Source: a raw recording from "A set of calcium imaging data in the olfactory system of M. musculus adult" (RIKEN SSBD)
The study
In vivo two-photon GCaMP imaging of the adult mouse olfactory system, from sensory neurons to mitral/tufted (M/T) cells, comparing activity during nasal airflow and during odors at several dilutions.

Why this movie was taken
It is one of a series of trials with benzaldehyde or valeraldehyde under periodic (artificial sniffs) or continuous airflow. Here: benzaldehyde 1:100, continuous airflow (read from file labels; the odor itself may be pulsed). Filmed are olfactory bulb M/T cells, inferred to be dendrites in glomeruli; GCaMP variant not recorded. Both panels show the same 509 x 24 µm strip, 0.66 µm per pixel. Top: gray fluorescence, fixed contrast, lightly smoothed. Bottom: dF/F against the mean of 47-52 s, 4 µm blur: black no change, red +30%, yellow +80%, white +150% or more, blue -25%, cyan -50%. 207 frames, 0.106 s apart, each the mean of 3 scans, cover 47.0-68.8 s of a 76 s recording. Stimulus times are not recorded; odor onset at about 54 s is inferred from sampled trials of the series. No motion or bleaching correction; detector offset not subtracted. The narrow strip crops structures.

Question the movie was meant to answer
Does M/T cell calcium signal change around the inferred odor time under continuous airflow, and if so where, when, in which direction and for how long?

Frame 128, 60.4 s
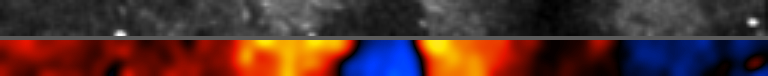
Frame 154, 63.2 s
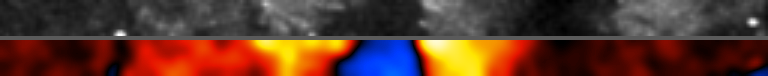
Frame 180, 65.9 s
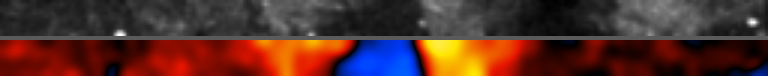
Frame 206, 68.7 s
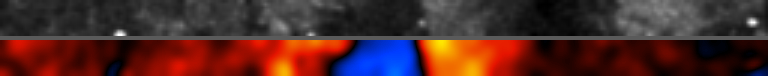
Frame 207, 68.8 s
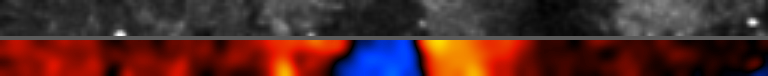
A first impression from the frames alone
Excitation outlasts the paced period by more than 7 s and declines only slowly. Seen: after the last shared trough near 61.0 s, the two strong tufts stay excited without the 0.6 s rhythm and sag slowly, still at about +15 to +65% at the end. Established: the middle tuft halved in about 0.5 s earlier, so indicator decay cannot explain seconds of persistence. Companion valeraldehyde trials, according to the notes, fall within about a second. Inference: benzaldehyde could linger in mucus, sensory transduction could deactivate slowly, or the bulb could hold a persistent state. Far-end neuropil drops near the end of pulsing, so persistence is glomerulus-specific even within this strip. Lingering odor could still produce that difference if only sensitive receptors detect the residue.

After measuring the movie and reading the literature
Benzaldehyde activity pattern lingers seconds after odor pulses
In all three benzaldehyde trials of one imaged strip, two smell-processing units in the mouse brain stayed switched on, and the one between them stayed dimmed, for at least 7 seconds after about ten odor pulses ended, while one of those same units switched off within about a second after valeraldehyde; whether leftover benzaldehyde in the nose is the cause was not tested.

First, what could not be tested: no odorant trace, valve record, sensory-axon movie, blank or dose series was available, so the cause is inference.

Seen. In the main trial about ten 0.6 s cycles end near 61.4 s. The first-recruited neighbour then falls from about +67% to +36%, the third tuft jumps from a +69% mean to +92% and ends at +61%, and the neuropil beyond the neighbour goes from +29% to +13.5%, with time constants near 10, 15 and 8 s. Their rhythm largely disappears. Baseline block differences stay below 2.5%.

All six movies show the same strip. The two tufts stay excited in 3 of 3 benzaldehyde trials and 0 of 3 valeraldehyde trials; the neuropil persists in only 2 of 3, returning to baseline under periodic airflow. The third tuft is the one fair same-unit control: valeraldehyde drives it to display saturation, yet it falls with a time constant near 0.6 s, against 15-17 s after benzaldehyde. Indicator kinetics, bleaching, motion, blur or cropping cannot make that difference. Valeraldehyde endings are not perfectly clean: a thin border line and the middle tuft take seconds. Both odors share a paced period of about 6 s.

The persisting pattern is the pulse-plateau pattern (correlation 0.92-0.96 in 3 of 3) with gain falling slowly, though the strongest units dominate this number. It includes the middle tuft, which fired first and then stayed depressed in 3 of 3. In the single periodic benzaldehyde trial that tuft's sniff rhythm stays absent (23% before, 0.3% after) while the far tuft keeps its own; one trial, and a dark floor is not excluded.

Inferred. Benzaldehyde retained at the epithelium or in the line is my best guess (about 55%), with slow transduction (15%), a bulbar state (15%) and continued delivery (13%) open. The bulbar rival is weakened because post-odor patterns in the nearest paper opened, PMC13066794, are inverted relative to the odor pattern; here the sign is kept. The third tuft's step-up at offset hints that pulses partly suppress it, but the neighbour shows no step and phases disagree in the periodic trial, so this stays a hint.

The record has no paper text. The likely source, Iwata et al. 2017, and the closest older paper, PMC3761593, could not be read, so prior reporting is not excluded. What is left as new is small: a same-sign, odor-dependent after-response in one strip, apparently one animal, three trials per odor, probably stimulus-side.

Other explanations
None of these was tested directly.
(a) Slow sensory transduction or receptor unbinding without free odorant, about 15%. For: odor-specific, same map. Not separable from retained odorant here.
(b) Persistent bulbar network state, about 15%. For: after-responses in mouse bulb are known; E steps up at offset in 3/3. Against: published OFF patterns are inverted relative to ON, here r is about +0.95; strong valeraldehyde drive of E leaves no such state (0/3).
(c) Odor delivery continued without pulsing (leak, dead volume, schedule), about 13%. For: no valve record. Against: same paced duration for both odors; A drops at offset.
(d) Imaging or display artefact, <2%. Opposite signs side by side, 3/3 against 0/3 by odor, small shifts.
(e) Indicator decay: excluded for E by its fast fall after valeraldehyde; not independently excluded for C, which valeraldehyde drives only to about +10% (though that falls with tau 0.7-1.05 s).
Side reading, weak: pulses may be partly inhibitory, since E peaks about 0.3-0.4 s later in the cycle than after valeraldehyde (3/3) and steps up at offset. But F and B peak late only in the 2 continuous trials, not in 106 (0.21 and 0.32 s), C does not step up, and a plain latency difference would also give the phase.

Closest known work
NEAREST OPENED: PMC13066794, mouse and locust post-odor dynamics. Same: M/T glomerular dendrites, GCaMP, odor-specific activity long after a 5 s odor (decodable over the ~50 s interval), PID-checked delivery. Differs: its OFF pattern is inverted relative to ON (median angle about 124 deg). Left as new here: a same-sign persistence of the plateau pattern, in 3/3 benzaldehyde trials of one strip, without proof that odorant was gone.
PMC3761593 (Patterson et al. 2013 PNAS; not available): by title and as cited in PMC13066794, post-odor activity in mouse bulb is already known; it may contain the same thing.
PMC6597857 (opened, passages): mitral excitation outlasting sensory input after one inhalation; different stimulus.
PMC3578271 (opened, passages): transient juxtaglomerular OFF responses; different cells.
PMC5719977 (opened, passages): history dependence in mitral cells; no matching persistence in the passages read.
PMC9352350 (opened, passages): a glomerulus responding to benzaldehyde at an estimated 8E-11 M, making responses to traces plausible; no decay data found.
PMC6826284 (opened, passages): odorant sorption in the nose; no benzaldehyde after-response found.
PMC7335155, PMC7378796 (opened, passages): cite Iwata 2017; context only. PMC4585128, PMC6397952 (opened): nothing relevant found by the words searched.

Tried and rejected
Motion or focus: bright-spot shifts <=1.2 enlarged px (105), 3.4 (104), <=0.35 (106), same persistence. One registration in 109 and 108 failed (24 px jump at 80-95), so left-spot shifts there are unreliable at that window.
Bleaching: opposite signs side by side.
Projection/averaging/excerpting: 3-scan averaging, 4 um blur and the narrow crop cannot make seconds of signal, and the same processing gives 0/3 with valeraldehyde. Blur and cropping can mix C, D and E at borders and hide neighbouring units. Unsubtracted offset biases percentages, and the gray panel agrees in direction only. The colour scale clips at +150%, hitting valeraldehyde A and E. The excerpt ends at 68.8 s, so the return to baseline is unseen.
Residual sniff-locking of C in 106 as proof of nasal drive: rejected, since C had baseline rhythm too (13.0 before, 7.4 after).
Exceptions to a clean 1 s valeraldehyde ending: a line at x 420-428 decays over seconds (56 to 7%); A is still at 20.5% at 6.5-7.5 s in 110; D stays below baseline about 4-6 s. Some exponential fits failed or are meaningless (A in 105; F and B in 106) and were not used.

